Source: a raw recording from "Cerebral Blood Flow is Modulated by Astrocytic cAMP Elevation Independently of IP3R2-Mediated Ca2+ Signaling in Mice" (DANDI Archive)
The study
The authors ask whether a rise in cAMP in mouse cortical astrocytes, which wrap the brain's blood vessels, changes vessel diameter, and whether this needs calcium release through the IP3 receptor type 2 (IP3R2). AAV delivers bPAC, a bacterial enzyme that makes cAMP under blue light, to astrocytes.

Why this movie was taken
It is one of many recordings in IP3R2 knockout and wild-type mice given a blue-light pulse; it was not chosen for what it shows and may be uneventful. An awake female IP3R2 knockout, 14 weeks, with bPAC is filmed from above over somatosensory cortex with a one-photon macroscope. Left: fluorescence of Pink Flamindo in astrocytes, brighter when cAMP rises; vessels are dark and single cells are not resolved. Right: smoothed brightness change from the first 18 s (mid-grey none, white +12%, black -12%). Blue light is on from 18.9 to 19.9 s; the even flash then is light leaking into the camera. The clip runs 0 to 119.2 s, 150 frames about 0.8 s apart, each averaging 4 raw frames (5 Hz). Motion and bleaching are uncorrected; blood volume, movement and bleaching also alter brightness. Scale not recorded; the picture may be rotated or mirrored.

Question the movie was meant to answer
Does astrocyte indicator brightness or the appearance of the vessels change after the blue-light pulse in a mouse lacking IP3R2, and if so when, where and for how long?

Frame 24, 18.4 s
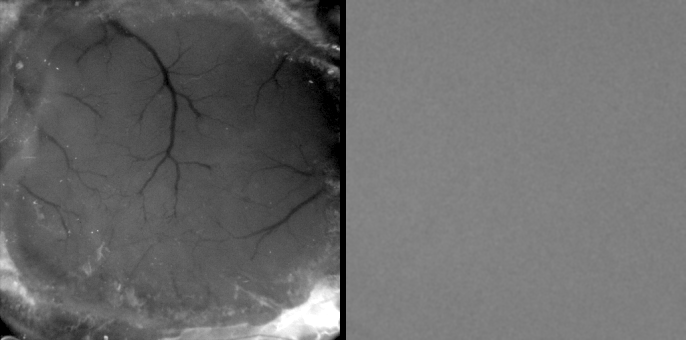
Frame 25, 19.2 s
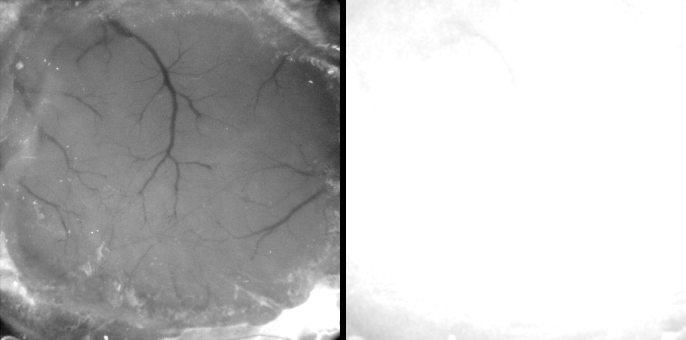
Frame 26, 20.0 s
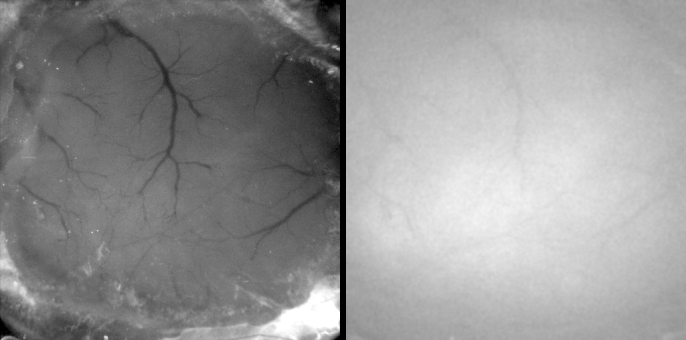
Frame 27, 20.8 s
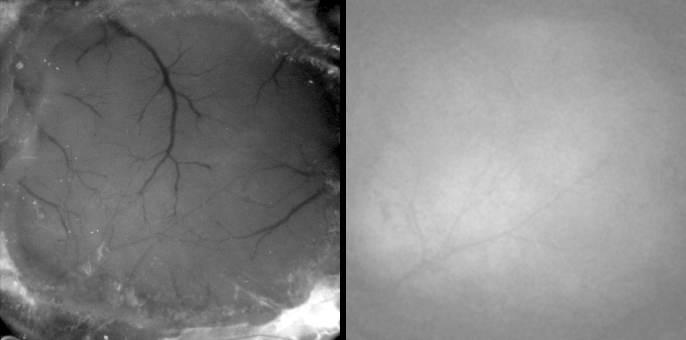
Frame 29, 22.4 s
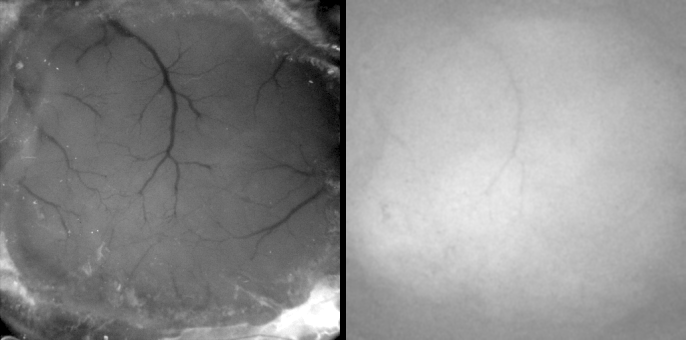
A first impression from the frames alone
One pale vessel tree darkens selectively for two to three seconds right after the pulse, while the dark trunk's trace fades. Seen: at 20.8 s several thin dark lines converge toward the lower margin along vessels hardly visible in the raw image. The main trunk's trace is nearly absent then, and by 22.4 s the pattern swaps: the trunk and its lower fork are dark and the pale tree is nearly gone. Inference: a fast arterial dilation, followed by a change in the draining tree's filling or oxygenation. Established: blue light alone can relax surface arterioles and spare veins (PMC5290324), so astrocyte cAMP is not required; startle is another option. In the sheets shown, no other frame outlines this tree alone as clearly. The swap from one tree to the other would fit arterial-then-venous order, but the 20.0 s frame is contaminated by leak and this is one trial.

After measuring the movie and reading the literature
Faint vessel tree darkens briefly after light pulse
In one recording, about two seconds after a blue-light pulse, a branching surface vessel tree that is nearly invisible at rest darkens for about one frame while the large dark vessel does not; it may be an artery widening briefly, but this was clear in only one of six movies and its cause is untested.

What is missing comes first. Vessel identity, vessel diameter, the unaveraged 5 Hz frames and a bPAC-free illuminated mouse were not available, and the same mouse's other trial has movement before the pulse. Cause and mechanism are therefore untested.

What is seen is real in this movie. At 20.8 s (frame 27) a four-branched tree, nearly invisible in the resting image, is drawn in dark lines toward the lower-left margin, while the thick dark trunk is almost blank. All four branches dip. On a path drawn without frame 27, and with indicator rise, drift and trunk regressed out, frame 27 stands at -0.22% (SD 0.044), the lowest of 149 frames; the left panel gives -0.25%. So smoothing of the change panel did not produce it. Averaging four raw frames could not create it but blurs its timing. Shift is 0.03 px or less, and the lower edge is dimmer at frame 27 than in its neighbours, so leak is not the cause. A trace on the resting image was weaker, -2.2 SD.

Three details need correcting. The excess lasts about one 0.8 s frame, not two to three seconds. Frame 26 keeps about a fifth of the leak, which darkens the trunk more than the tree. The trunk's fading and return lie within its usual fluctuation.

It is clear in 1 of 6 movies. The wild type gives weaker support (about 2.5 SD, ranks 4 and 5), the same mouse's second trial less (about 1.7 SD), and one knockout has the opposite sign. By eye, the last two knockouts show either lines with a dark trunk or nothing.

The first reader proposed artery first, vein after. Resting contrast, layout in other mice and timing fit: awake pial arteries peak 1.3-2 s after a brief whisker stimulus. One result goes against it. In late frames where the trunk is brightest, the tree does not darken (+0.05%), and tree and trunk correlate positively, r=0.42, which a dilating artery beside an oxygenated vein would not predict. I put arterial filling at about 55%, and the order of events as undecided.

The nearest opened paper is PMC5290324: blue light alone relaxes surface arterioles and spares veins. Startle or cAMP could also act; cAMP is the least favoured because the dip ends while the indicator stays high. The source paper was not found; its title already claims that astrocyte cAMP changes flow without IP3R2. What is left is small: a brief vessel-selective signal within one cAMP recording, and a caution that early frames mix blood and indicator.

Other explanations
Identity and trigger are separate questions. Triggers below are conditional on a real arterial response.
1. Light-driven arterial relaxation without cAMP (about 35%). For: PMC5290324, blue light dilates surface arterioles and spares veins in naive mice. Against: power unknown, and most illuminated movies here lack a clear transient.
2. Startle, arousal or slight movement (about 35%). For: awake mouse, brief, inconsistent. Against: no image shift in this trial, which does not exclude arousal.
3. Astrocyte cAMP from bPAC (about 15%). For: cAMP is rising. Against: the excess ends within about 1 s while the indicator stays high for about 30 s.
4. Spontaneous vasomotion or breathing coinciding with the pulse (about 15%). For: one trial, one frame. Against: the largest tree-alone frame of 149 falls right after the pulse.
Not an arterial response at all (about 45% in total): a venous tree whose filling or oxygenation changed, since tree and trunk covary late, about 25%; residual leak, movement or path choice, about 10% (against); another tissue-contrast effect, about 10%. The indicator rise alone explains the sustained faint trace but not frame 27.

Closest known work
Nearest: PMC5290324 (passages opened): blue light alone dilates surface arterioles and not veins in naive mice. Same: blue light, selectivity among surface vessels. Differs: vessel test in olfactory bulb with plasma dye and measured diameter, light trains, no bPAC. Left as new: only that a selective single-frame dip shows up inside a cAMP-indicator movie.
PMC7481125 (passages opened): awake pial arteries peak 1.3-2 s after a 0.3 s whisker stimulus, mean 7.5% dilation. Same: timing. Differs: sensory stimulus, direct diameter.
PMC4468581 (passages opened): ChR2 in astrocytes, flow rise with onset 0.7 +/- 0.7 s, anaesthetised. Differs: channelrhodopsin, laser speckle.
PMC11931294 (passages opened): at locomotion onset draining-vein haemoglobin falls before artery and vein rise. Same: opposed signals by vessel type. Differs: locomotion trigger.
PMC12119086 (abstract only): blood absorption contaminates fluorescence imaging. PMC5544736 (abstract only): Pink Flamindo excitation 567 nm, emission 590 nm.

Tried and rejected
A threshold mask scattered over noise was replaced by traced paths. Tracing on the resting image was weak. Path-selection bias was tested by self-traced frames, displaced waypoints and traces made without frame 27. With frame-27-free traces and the trunk regressed out, the wild-type repeat dropped to about 2.5 SD and rec_16130293 turned positive, so my earlier view that the wild type repeats it clearly was withdrawn. rec_16130293 displaced null: -0.45 against -0.353 +/- 0.078, not distinct. Leak and shift were rejected as the cause at frame 27. Smoothing of the right panel was rejected: the left panel gives the same dip. Four-frame averaging cannot create a tree-shaped dip but hides its true onset, size and length.

